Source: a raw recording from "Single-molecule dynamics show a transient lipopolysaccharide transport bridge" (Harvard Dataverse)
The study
The authors label one subunit of the machine at a time (LptA, B, C, D or E) in bacteria, inferred to be live Escherichia coli, and film it by TIRF, which lights only the cell side next to the coverslip. These proteins carry LPS from the inner to the outer membrane. Fast recordings (0.1 s per frame) are for tracking; slower ones are for spot lifetimes.

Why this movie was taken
It is one of many in an arabinose series (labels 0, 1, 5, 15, 30; concentrations unknown) inducing LptC(G153R), a mutant with disrupted binding to LptA. This one is dose 30. Grey is labelled LptC, the inner-membrane-anchored subunit; tag and dye are unknown, and the record does not make clear whether the labelled copy is the mutant. "43min" in the file name is unexplained. No stimulus during the movie; no cell outlines. Single panel, 30.7 µm square, 0.080 µm per pixel, 150 frames, 0-15.2 s, the start of a 51 s recording. Smoothed, static background subtracted, fixed contrast, no bleach or drift correction. Spots can vanish by bleaching, blinking or leaving the lit zone; some may be dye on the glass. Brightness and spot counts cannot be compared between movies.

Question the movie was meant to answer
How do labelled LptC spots behave over time, moving or staying in place, in cells induced for LptC(G153R)?

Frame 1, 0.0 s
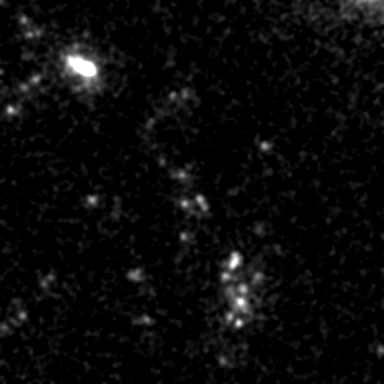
LptC is one link in the machine that carries LPS across the cell envelope. In *E. coli*, the ATPase LptB drives LptF and LptG to lift LPS out of the inner membrane and pass it to LptC, which is held there by a single helix. LptC's periplasmic domain hands it to LptA, which forms a bridge to LptD and LptE in the outer membrane. An LptC locked into that bridge should be nearly immobile, whereas an unbridged one should diffuse in the inner membrane. G153R weakens LptC's grip on LptA, so the test is whether LptC in induced cells stays put or wanders. If the labelled copy is wild type, the mutant could still affect it by competing for LptB, LptF and LptG.

At the start, labelled LptC appears as sparse, discrete spots, probably single molecules or a few together. The densest group spans about 6 by 3 µm, too broad for one typical *E. coli*, so it probably covers adjacent cells. Some spots are round, while others are stretched, either by movement within the 0.1 s exposure or because two molecules lie close together. The saturated, roughly 2 µm body could be a heavily labelled cell or a clump of dye. One frame cannot separate bridged from free LptC.

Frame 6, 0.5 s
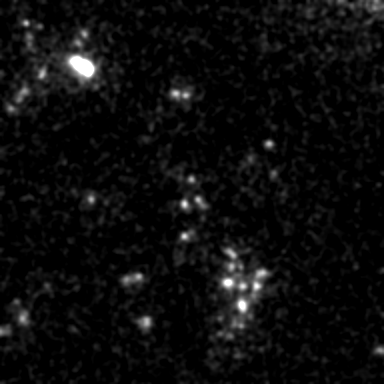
Labelled LptC now shows two behaviours, some spots holding position and others shifting. Two compact spots in the sparse group beside the densest cluster stay within roughly 0.2 µm for the whole half second. In other work, GFP-tagged TatA diffused in the *E. coli* inner membrane at about 0.13 µm²/s and a model single-helix protein at about 0.4 µm²/s (PMC4276291), so a free LptC would be expected to move about 0.5-0.9 µm in that time. These copies are probably held, by the LptA bridge or some other anchor. Dye stuck to the glass would look the same.

In the densest cluster, the pattern rearranges almost frame by frame. The elongated patch at one end breaks into weaker spots, while on one flank a spot appears at 0.2 s and seems to advance about 1 µm by 0.5 s. That fits LptC wandering in the membrane, as expected if its link to LptA is weakened, although it is fast for these rates, crowding leaves identities uncertain and blinking could mimic some steps. One bright spot within the cluster shifts by about 0.35 µm, less than the others but too much to count as held.

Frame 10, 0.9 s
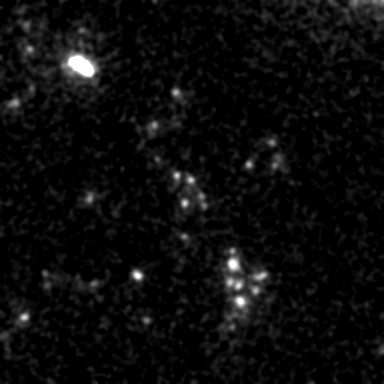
The two behaviours persist, and the held LptC copies now strengthen the case for anchoring. The two compact spots in the sparse group remain within about 0.1 µm after 0.9 s, and the saturated body barely shifts, so stage drift is not hiding motion. The lower spot dims in place, more consistent with dye bleaching, blinking or slight lift from the coverslip than with LptC wandering off. Bridging to LptA could hold these copies, but so could another anchor or the glass.

In the densest cluster, a stretched patch gives way at 0.7 s to a bright, compact spot, which then creeps inward by about 0.3 µm. Two LptC copies may have overlapped, or one may have slowed enough to concentrate its light. Another bright spot there also shifts roughly 0.3 µm, within reach of slow membrane diffusion. Beyond the cluster, an LptC pair becomes one sharp spot by 0.9 s near one partner's original position; overlap or loss of the other would fit, so this is not evidence of binding.

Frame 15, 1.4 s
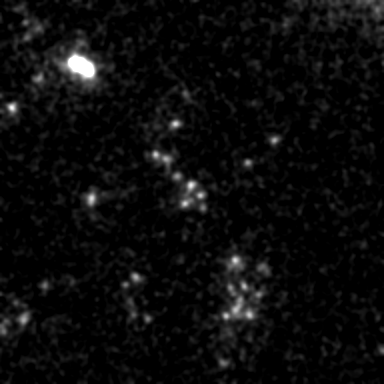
Labelled LptC again shows both held and shifting copies, and overlap now better explains the single sharp spot noted at 0.9 s. It stretches at 1.1 s, then resolves into two weaker spots about 1 µm apart. Two LptC copies probably overlapped and separated without binding, although a second copy blinking on nearby remains possible.

In the densest cluster, a bright spot shifts only about 0.3 µm before fading by 1.4 s, while another gives way to a changing chain of weaker spots, consistent with continued LptC movement, with some bleaching or blinking.

Within the sparse group, several copies keep their arrangement, but one shifts about 0.5 µm. A copy between this group and the cluster stays put until 1.3 s, then vanishes, probably by bleaching or blinking. Another, beyond the cluster's far end, appears at 1.0 s and holds position. Such pauses fit anchored LptC, but neither LptA bridging nor glass attachment is distinguished.

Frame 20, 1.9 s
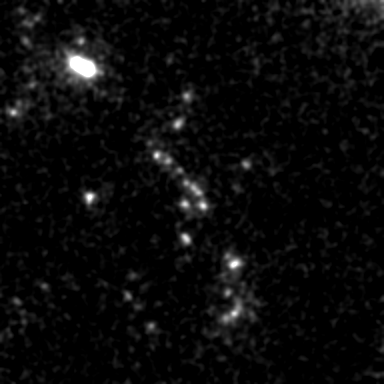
Labelled LptC remains a mix of held and shifting copies, and this interval shows that a dimming spot need not mean LptC has left. The copy between the narrow diagonal row and the broader patch, which vanished at 1.3 s, relights abruptly at 1.6 s within about 0.1 µm of the same place and stays within about 0.2 µm. Its dye probably blinked while the molecule, or its anchor on the cell or glass, stayed put; a second LptC arriving at exactly that spot is less likely. Similarly, an isolated copy to one side weakens at 1.6-1.7 s and is bright again at 1.9 s in nearly the same place, so dye blinking or small changes in height above the coverslip are likely.

In the row, copies rearrange along a line while one beside it stays put, perhaps because a cell's length confines them. In the broader patch, one spot breaks into a diffuse group, then becomes compact again at 1.9 s, fitting mobile copies overlapping. Other copies there disappear, probably by bleaching or blinking. None of this identifies LptA as the anchor.

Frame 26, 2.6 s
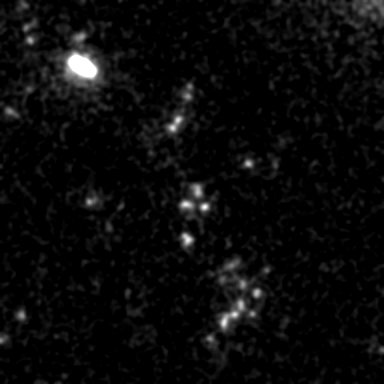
Labelled LptC keeps its two behaviours, and one held site has now lasted the whole 2.6 s. The copy between the diagonal row and the broader patch, lit since the start except for the brief gap near 1.4 s, keeps its centre within about 0.3 µm, as do two copies at the row's lower end since 1.9 s. Its slight shift and two-part shape from 2.1 s suggest that a second dye has lit beside the first. Free diffusion at the rates given earlier would usually carry a copy well beyond this, so an anchor is likely, though LptA remains only one candidate.

Copies in the row's upper half fade from 2.3 s and are gone by 2.6 s. Bleaching, blinking or departure could each explain this. The row spanned over 5 µm, so it may cross two cells end to end.

In the broader patch, a bright spot breaks up at 2.2 s, briefly re-forms, then gives way to scattered weaker spots, fitting mobile LptC copies that overlap and separate. The isolated copy dims abruptly at 2.3 s but stays nearby, perhaps because one of several dyes went dark.

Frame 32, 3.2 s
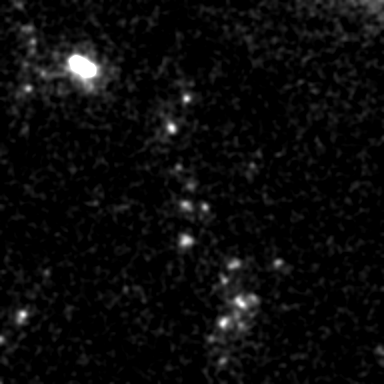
Labelled LptC is still partly held and partly mobile, and the held copies now set a tighter limit. The copy between the row and the broader patch remains within about 0.3 µm of its starting place after 3.2 s, so its apparent diffusion must be far below that of a free single-helix protein. A bridge to the outer membrane could do this: linking the inner-membrane protein TolA to outer-membrane proteins slows it to their pace (PMC5852019). Yet TonB, another inner-membrane protein that reaches across the periplasm, stays within about 0.27 µm without ligand (PMC5147803), so confinement alone does not prove a bridge, and dye on the glass would also sit still. Both copies at the row's lower end hold too, while one just above them moves by about 0.6 µm in half a second, then fades. That distance is what ordinary diffusion would give, so this copy may be unbridged.

In the row's emptied upper half, a copy emerges at 2.8-2.9 s and weakens by 3.2 s, so LptC can still reach that region or recover from blinking there. An isolated copy about 7 µm away vanishes abruptly at 3.1 s, probably by bleaching or blinking. The broader patch blurs, then sharpens by 3.2 s, again fitting overlapping mobile copies.

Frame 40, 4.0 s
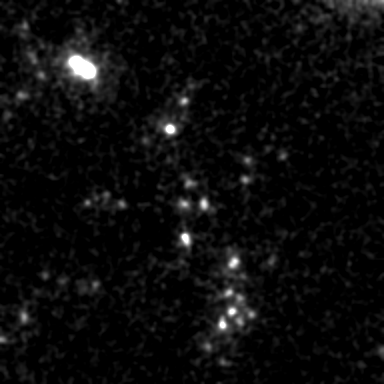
LptC's held sites now look like places where a copy may jitter or more than one may gather, rather than fixed points. The compact spot just above the broader patch stays within about 0.2 µm, yet it stretches at 3.5-3.6 s, rounds up at 3.7 s and stretches again at 4.0 s. Confined movement or two overlapping copies would do this, and a single dye fixed to glass fits less well, though noise distorts weak spots. "Copy" in my earlier notes may therefore undercount molecules.

Just above it, two spots about 1.6 µm apart change oppositely: the left brightens and then dims, while the right dims and then brightens. Both keep their places, so independent blinking or passing copies is likelier than exchange between them.

The broader patch resolves into at least six spots by 3.5 s, then keeps rearranging, consistent with mobile LptC. Faint copies also appear to its far left and above it, the left ones persisting near two sites, perhaps revealing dimly labelled cells.

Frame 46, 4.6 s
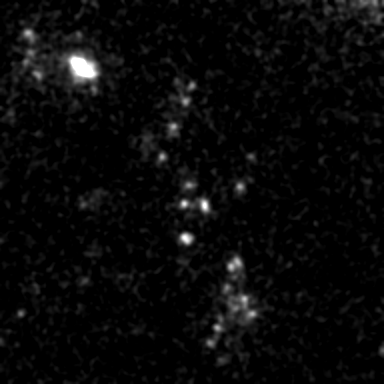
LptC's held state persists, but loss of light again need not mean loss of position. In the group beyond the diagonal row, toward the saturated body, a bright copy stays in place through 4.4 s, then dims abruptly at 4.5 s, leaving a weaker spot within about 0.3 µm. One of several dyes may have bleached or blinked, or one LptC copy may have left another behind.

The compact spot above the broader patch keeps its centre within about 0.2 µm while its long axis changes direction, supporting confined movement or several copies at one site, though dyes blinking independently in a small clump could also do this. The two spots just above it also hold. To their right, a weak spot ends up about 0.5 µm away by 4.2 s and then stays nearby, as if mobile LptC paused.

In the broader patch, a bright spot holds until 4.3 s, then breaks up, again fitting mobile or blinking copies. The faint far-left groups largely fade, so they are weak evidence for lasting sites.

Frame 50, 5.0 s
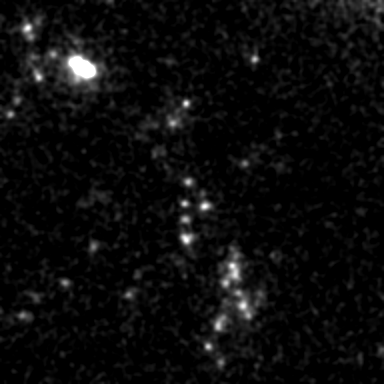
LptC's held sites appear to host passing partners. Above the broader patch, the right-hand spot of the held pair keeps its place, but at 4.8 s a tail about 1.2 µm long extends from it up the diagonal row, and by 5.0 s it is compact again with a faint companion nearby. A mobile LptC moving along the row past an anchored one would do this, though blinking neighbours could too.

Another copy emerges between two held spots from 4.9 s, sharpening within about 0.3 µm, so LptC may be slowing there or recovering from a dark state.

The copy to the right that seemed paused is gone by 4.8 s. In the group toward the saturated body, the weaker spot left at 4.5 s does not fade but brightens at 4.9 s within about 0.4 µm, so at least one LptC or dye remains there. Meanwhile, an isolated copy lights abruptly at 4.8 s beyond that group and stays still. Its solitude makes dye on glass plausible. The broader patch keeps rearranging, consistent with mobile LptC.

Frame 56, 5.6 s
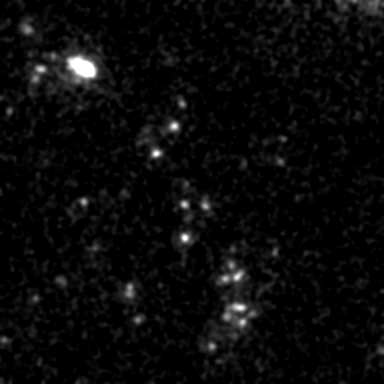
LptC's stays differ widely in length. The copy that sharpened between two held spots keeps its place through 5.3 s, then fades by 5.5 s, about 0.6 s after emerging. The compact spot below it holds for the whole interval and becomes rounder from 5.4 s, as if a neighbouring copy left or went dark. The solitary copy that lit at 4.8 s also holds, then disappears by 5.6 s. Bleaching or blinking could end such stays as readily as LptC's release.

At the diagonal row's upper end, a diffuse patch sharpens into a bright, compact spot between 5.4 and 5.6 s. LptC was last bright within about 0.2 µm of this place at 1.5-2.0 s, so a dark dye may have recovered at a lasting site, or a mobile copy slowed there.

In the broader patch, a bright spot stretches into two at 5.2 s. From 5.3 s the inner one, about 0.7 µm away, dominates and stays put. That could be one LptC moving and then pausing, or neighbours blinking. A gap opens across the patch by 5.4 s, perhaps marking a boundary between cells.

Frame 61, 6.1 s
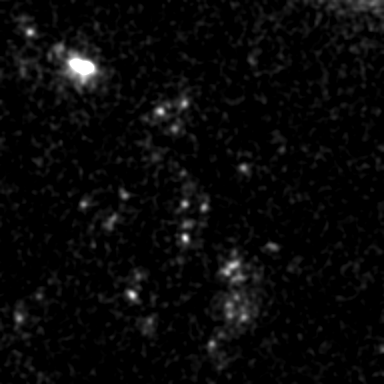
LptC's held state and its mobile state are now both clear among neighbouring copies. The compact spot above the broader patch has kept its centre within about 0.2 µm since at least 3.5 s, whereas free diffusion at even the slower rate given earlier would carry a copy about 1 µm. The pair above it also holds. A weak spot appears between them and the compact spot by 6.1 s, probably mobile LptC passing or a dye recovering.

To the lower left, labelled LptC is compact at 5.7 s, stretches into a dim streak by 5.9-6.0 s, then is compact and bright again about 0.4 µm away. That fits movement followed by a pause, although two blinking copies could mimic it.

The spot that sharpened at the row's upper end holds until 5.9 s, then fades, while another emerges from 5.8 s in the group toward the saturated body, over 3 µm away, so certainly a different copy, since the two overlap in time.

In the broader patch, the gap stays visible but partly fills by 6.1 s while spots rearrange on both sides, so a cell boundary there remains tentative.

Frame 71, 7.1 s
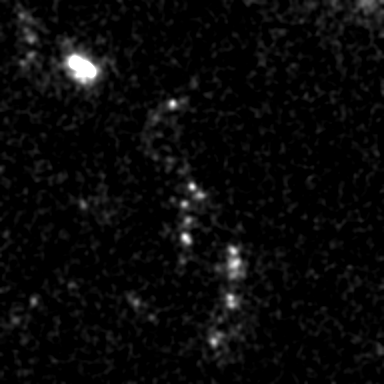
LptC's held copies now outline a column, and one of them may be letting go. Above the broader patch, the left spot of the held pair keeps its place, and a new copy emerges about 1.4 µm above it by 6.6 s and also stays. The right spot holds until 6.9 s, but by 7.1 s it is missing and a spot sits about 1 µm away. LptC may have been released and moved, although one dye darkening as another lit would look the same. The compact spot below stretches from 6.3 s and shows two weak parts at 6.9 s, then rounds up, supporting more than one dye there.

In the broader patch, scattered spots give way to two bright, compact ones about 3 µm apart by 6.6-6.9 s; both then broaden. Mobile LptC may have paused there, while other dyes darkened. The gap between them persists, modestly strengthening the cell-boundary idea.

The lower-left copy splits and fades, and an isolated copy disappears after 6.9 s, probably by bleaching or blinking.

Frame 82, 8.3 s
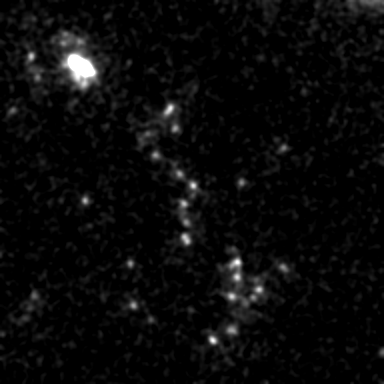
LptC's held state is now the clearest feature of the column. The upper copy, the left copy of the old pair and the compact spot below all keep their places within about 0.2 µm for another 1.2 s. The compact spot still changes its long axis and looks double at 8.1 s, again suggesting several dyes at one site. The copy I thought had been released lingers near its new position until about 7.5 s, seems to merge with its upper neighbour at 7.9 s and is gone by 8.1 s, so release remains unproven. A further copy lights at the top of the column by 7.5 s and stays.

In the broader patch, two copies at the far end also hold, one throughout and its neighbour from 7.5 s, while the rest scatter and regroup, so anchored and mobile LptC probably share cells. Spots now occupy the gap, weakening the cell-boundary idea.

The lower-left copy, which I had described as fading, brightens, dims and reappears within about 0.3 µm, fitting a held site that blinks.

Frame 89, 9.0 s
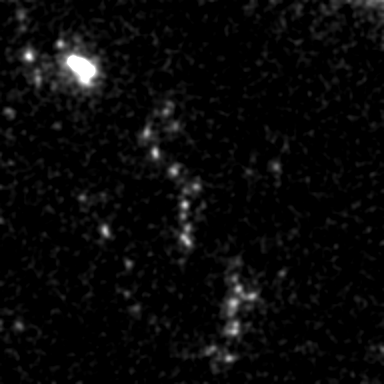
LptC's held sites persist even as their light comes and goes. The column's upper copy, the left copy of the old pair and the compact spot below keep their places; the compact spot stays bright through 8.9 s, then becomes dimmer and double, again fitting several dyes at one site. At the broader patch's far end, one of the two held copies fades by 8.5 s but is bright in the same place by 8.9 s, so blinking is likelier than release and replacement. Its outer neighbour fades too, and by 8.9 s two spots lie about 0.7 and 1.9 µm from its old position; moving LptC or newly lit dyes could explain that.

At the patch's opposite end, a bright spot peaks at 8.4-8.5 s and is gone by 8.8 s, while the spots between keep rearranging, consistent with mobile LptC briefly overlapping or pausing.

To the column's left, a copy lights at 8.4 s and stays within about 0.4 µm. An existing copy 2.6 µm away remains visible, so this is probably a different molecule, held or confined, on a cell or on glass.

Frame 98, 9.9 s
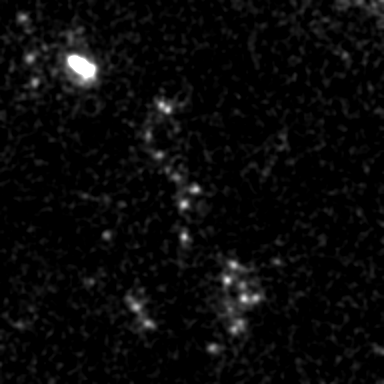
LptC's held sites in the column lose neighbours this time, leaving simpler spots behind. The middle copy and the compact spot below it both look double until 9.3 s, but are single by 9.8 s without moving more than about 0.2 µm. One dye per site probably bleached or blinked, or a mobile LptC left an anchored one. The top copy brightens in place, then dims abruptly after 9.6 s, while the one beside it fades and returns within about 0.3 µm. The copy to the column's left flickers off and on, but each time it returns up to 0.8 µm from where it was at 9.0 s, so slow movement or several blinking LptC copies fit better than one held molecule.

To the lower left, faint signal becomes a line of spots nearly 3 µm long, about one *E. coli* length, with two sharpening by 9.9 s. LptC may be spread along a cell there, though no outline confirms it.

The broader patch goes from a narrow file at 9.3 s to scattered spots, fitting mobile or blinking LptC.

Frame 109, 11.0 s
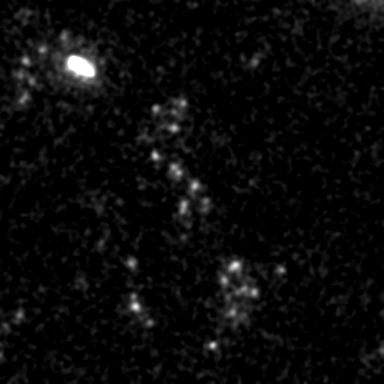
One of LptC's longest-held sites now goes almost dark without moving. The compact spot above the broader patch, lit with only brief dips since the start, is bright at 10.1 s, looks double at 10.3-10.4 s, then loses half its light within 0.1 s at 10.6 s and is a faint remnant by 11.0 s. Dimming in place, partly in an abrupt step, fits dyes bleaching or blinking better than anchored LptC diffusing away as a unit. The two copies above it hold, and two sites farther up brighten.

In the broader patch, most spots fade at 10.3 s, but one stays near its upper edge, is indistinct at 10.6 s and returns within about 0.3 µm, so a held copy probably sits among mobile ones.

At the lower left, two sites persist while a third flickers about 3.5 µm away. The roughly 5 µm total suggests more than one cell.

The copy left of the column reappears by 10.6 s, again displaced by about 0.6 µm and farther along the same line, as LptC moving along a cell or several dyes spread along it would.

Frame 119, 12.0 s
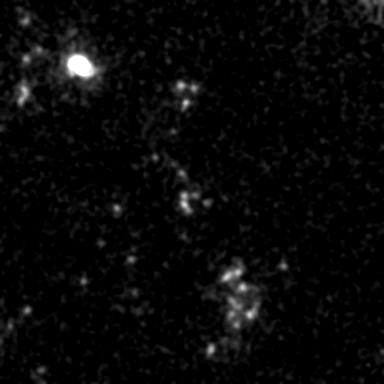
One LptC site called nearly dark last time turns out to blink. The compact spot above the broader patch stays faint through 11.5 s, brightens sharply at 11.7 s within about 0.2 µm of its old centre, then is almost gone again by 11.8 s. At least one dye there had probably been dark rather than bleached, though a mobile LptC pausing at the site could mimic this.

The left copy above it holds, while a spot on the diagonal row just above the pair advances toward them by about 0.7 µm in one second. That is close to what a free inner-membrane protein would cover, so this LptC is probably not bridged to the outer membrane, although its steps are small and steady. Higher up, one copy keeps its place as two appear above it by 12.0 s, while lower neighbours in the row fade.

At the lower left, one site returns within about 0.3 µm while two others fade to faint traces, so blinking complicates any lifetime read here. The broader patch keeps rearranging, again fitting mobile LptC, and the spot just beyond its end holds.

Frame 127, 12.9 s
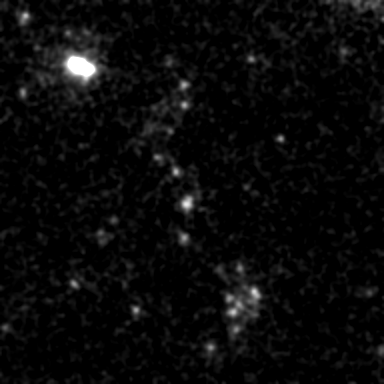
LptC's blinking sites show again that darkness does not mean release. The compact spot above the broader patch, almost gone earlier, returns at 12.4 s and stays within about 0.2 µm through 12.9 s. A second lit period at the same place makes a held, blinking dye likelier than separate mobile LptC copies pausing there. A lower-left site also lights by 12.1-12.3 s, fades, and returns at 12.9 s within about 0.2 µm.

Higher up, the left copy of the old pair looks elongated or double until 12.7 s and is compact by 12.9 s, while its two neighbours to the right fade by 12.8 s. One of these is the spot that had been advancing toward the pair; it moves about 0.3 µm further, then stays from 12.2 s until it fades. These LptC copies may have bleached, blinked or joined the left one; no track shows a merger. Farther up the row, another copy shifts by about 0.4 µm and then stays, consistent with mobile LptC pausing.

In the broader patch, a bright central copy stays put at 12.4-12.5 s before dimming, as surrounding LptC keeps rearranging. The copy just beyond its end dims too, but holds position.

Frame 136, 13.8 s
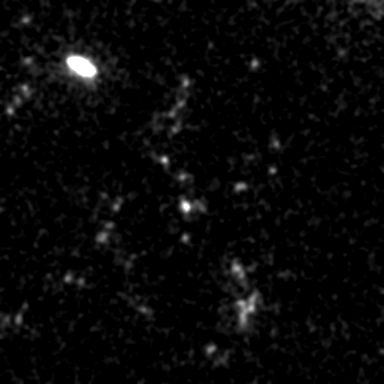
LptC's most durable site now draws changing neighbours while itself staying put. The left copy of the old pair turns brighter and compact by 13.1 s and keeps its place within about 0.3 µm. A second spot shows about 0.9 µm above it at 13.5 s and is gone by 13.7 s. Another, about 1.3 µm to its right at 13.8 s, lies within about 0.3 µm of where the pair's right-hand copy used to sit, so that site may be lasting too, with LptC or its dye coming back there. Mobile LptC passing an anchored copy could explain the upper neighbour, as would separate dyes blinking. The compact spot below dims at 13.1-13.2 s but never leaves its position.

To the right of the column, LptC glows weakly, is lost at 13.3 s and returns by 13.5 s within about 0.3 µm, another probable held, blinking site.

In the broader patch, one flank copy holds from 12.9 s and peaks at 13.3 s, then weakens as a bright spot appears about 1.4 µm away by 13.7 s. Release followed by diffusion is possible in that time, but crowding prevents a secure track.

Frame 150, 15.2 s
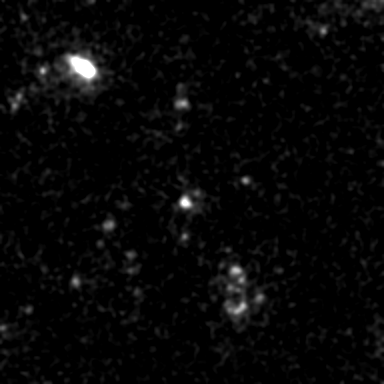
LptC's most durable site, the left copy of the old pair, now sits in a crowd that forms and clears. By 14.5 s four spots lie within about 1.5 µm. The one 0.9 µm above it is last distinct at 14.9 s; at 15.0 s the held spot is brighter and about 0.2 µm nearer that position. The compact spot below moves only about 0.1 µm, so this is not drift. Overlap with a mobile neighbour fits, as would different dyes lighting within a small cluster.

In the broader patch, LptC keeps rearranging, yet a spot at the near end stays within about 0.3 µm, so held and mobile copies probably coexist there. The copy beyond the far end fades by 14.7 s. Right of the column, LptC shifts by about 0.6 µm at 13.9 s, fades by 14.3 s and returns at 14.9 s within about 0.1 µm of where it was last seen, so it both moves and pauses or blinks, and does not mark one fixed site.

By the end, both behaviours persist, but neither can be attributed to G153R from this recording.

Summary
LptC is anchored in the inner membrane by one helix. It takes LPS lifted by LptB, LptF and LptG and passes it to LptA, which bridges to LptD and LptE in the outer membrane. A bridged LptC should barely move, while an unbridged one should wander.

From 0 to 15.2 s, labelled LptC showed both behaviours. In the column, two sites about 2.7 µm apart stayed within about 0.3 µm of the same places. The upper one was lit in every frame and gained and lost close neighbours, notably at 14.5-15.0 s. The lower one was lit from the start to about 10.6 s apart from brief dips, clearest at 1.4 s, nearly darkened by 11.0 s, flashed at 11.7 s and returned at 12.4 s, which fits held, blinking dyes.

In the broader patch, spots rearranged throughout, as mobile LptC would, though blinking added to the change. Added over the whole movie, the spots trace narrow rods, about 2.6-4.4 µm long where they lie apart, matching *E. coli* cells. The column is one rod, the diagonal row two end to end, and the patch several side by side. Most labelled LptC is therefore probably on cells.

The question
The movie answers the question partly. Labelled LptC does both: some spots hold position for seconds while others move or rearrange. Holding is clearest at the two column sites. Movement is best supported in the broader patch at 0.2-0.5 s and by two shifts along the diagonal row, about 0.6 µm in half a second near 3 s and 0.7 µm in one second near 12 s. Both distances fit ordinary diffusion of an inner-membrane protein at 0.1-0.4 µm²/s (PMC4276291).

Crowding prevents secure tracks, and blinking limits lifetime estimates. The frames do not separate LptA bridging from another anchor or dye on glass. In an uninduced recording of the same series that shows cell outlines, spots also fill cells, and the longest-lasting bright spot lies off any cell, so a site that never moves could be dye. Without matched tracking across doses, or knowing which LptC copy is labelled, neither behaviour can be attributed to G153R.

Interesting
1. Held sites gain and lose neighbours (4.8-5.0, 9.3-9.8, 14.5-15.0 s). LptC may visit places where transport machines cluster, or several dyes may blink there. Confidence is low to moderate. Two-colour imaging of LptC with LptD, plus bleaching-step counts and a glass control, would test this.

2. Several places that light again and again lie near the ends of the rods: the lower column site, both ends of the diagonal row, and one in the group toward the saturated body. LptC may be held or crowded at cell poles, or aggregates or dye may collect there. The upper column site, about 1 µm from an end, does not fit. Confidence is low. Cell outlines and a pole marker would test it.

3. The column holds mostly still copies while the nearby patch mostly rearranges. Cells may differ in how much mutant they make, since arabinose promoters can switch on unevenly between cells, but density or glass-bound dye could also explain it. Confidence is low. Cell outlines and a reporter of induction in each cell would show whether mobility follows expression.

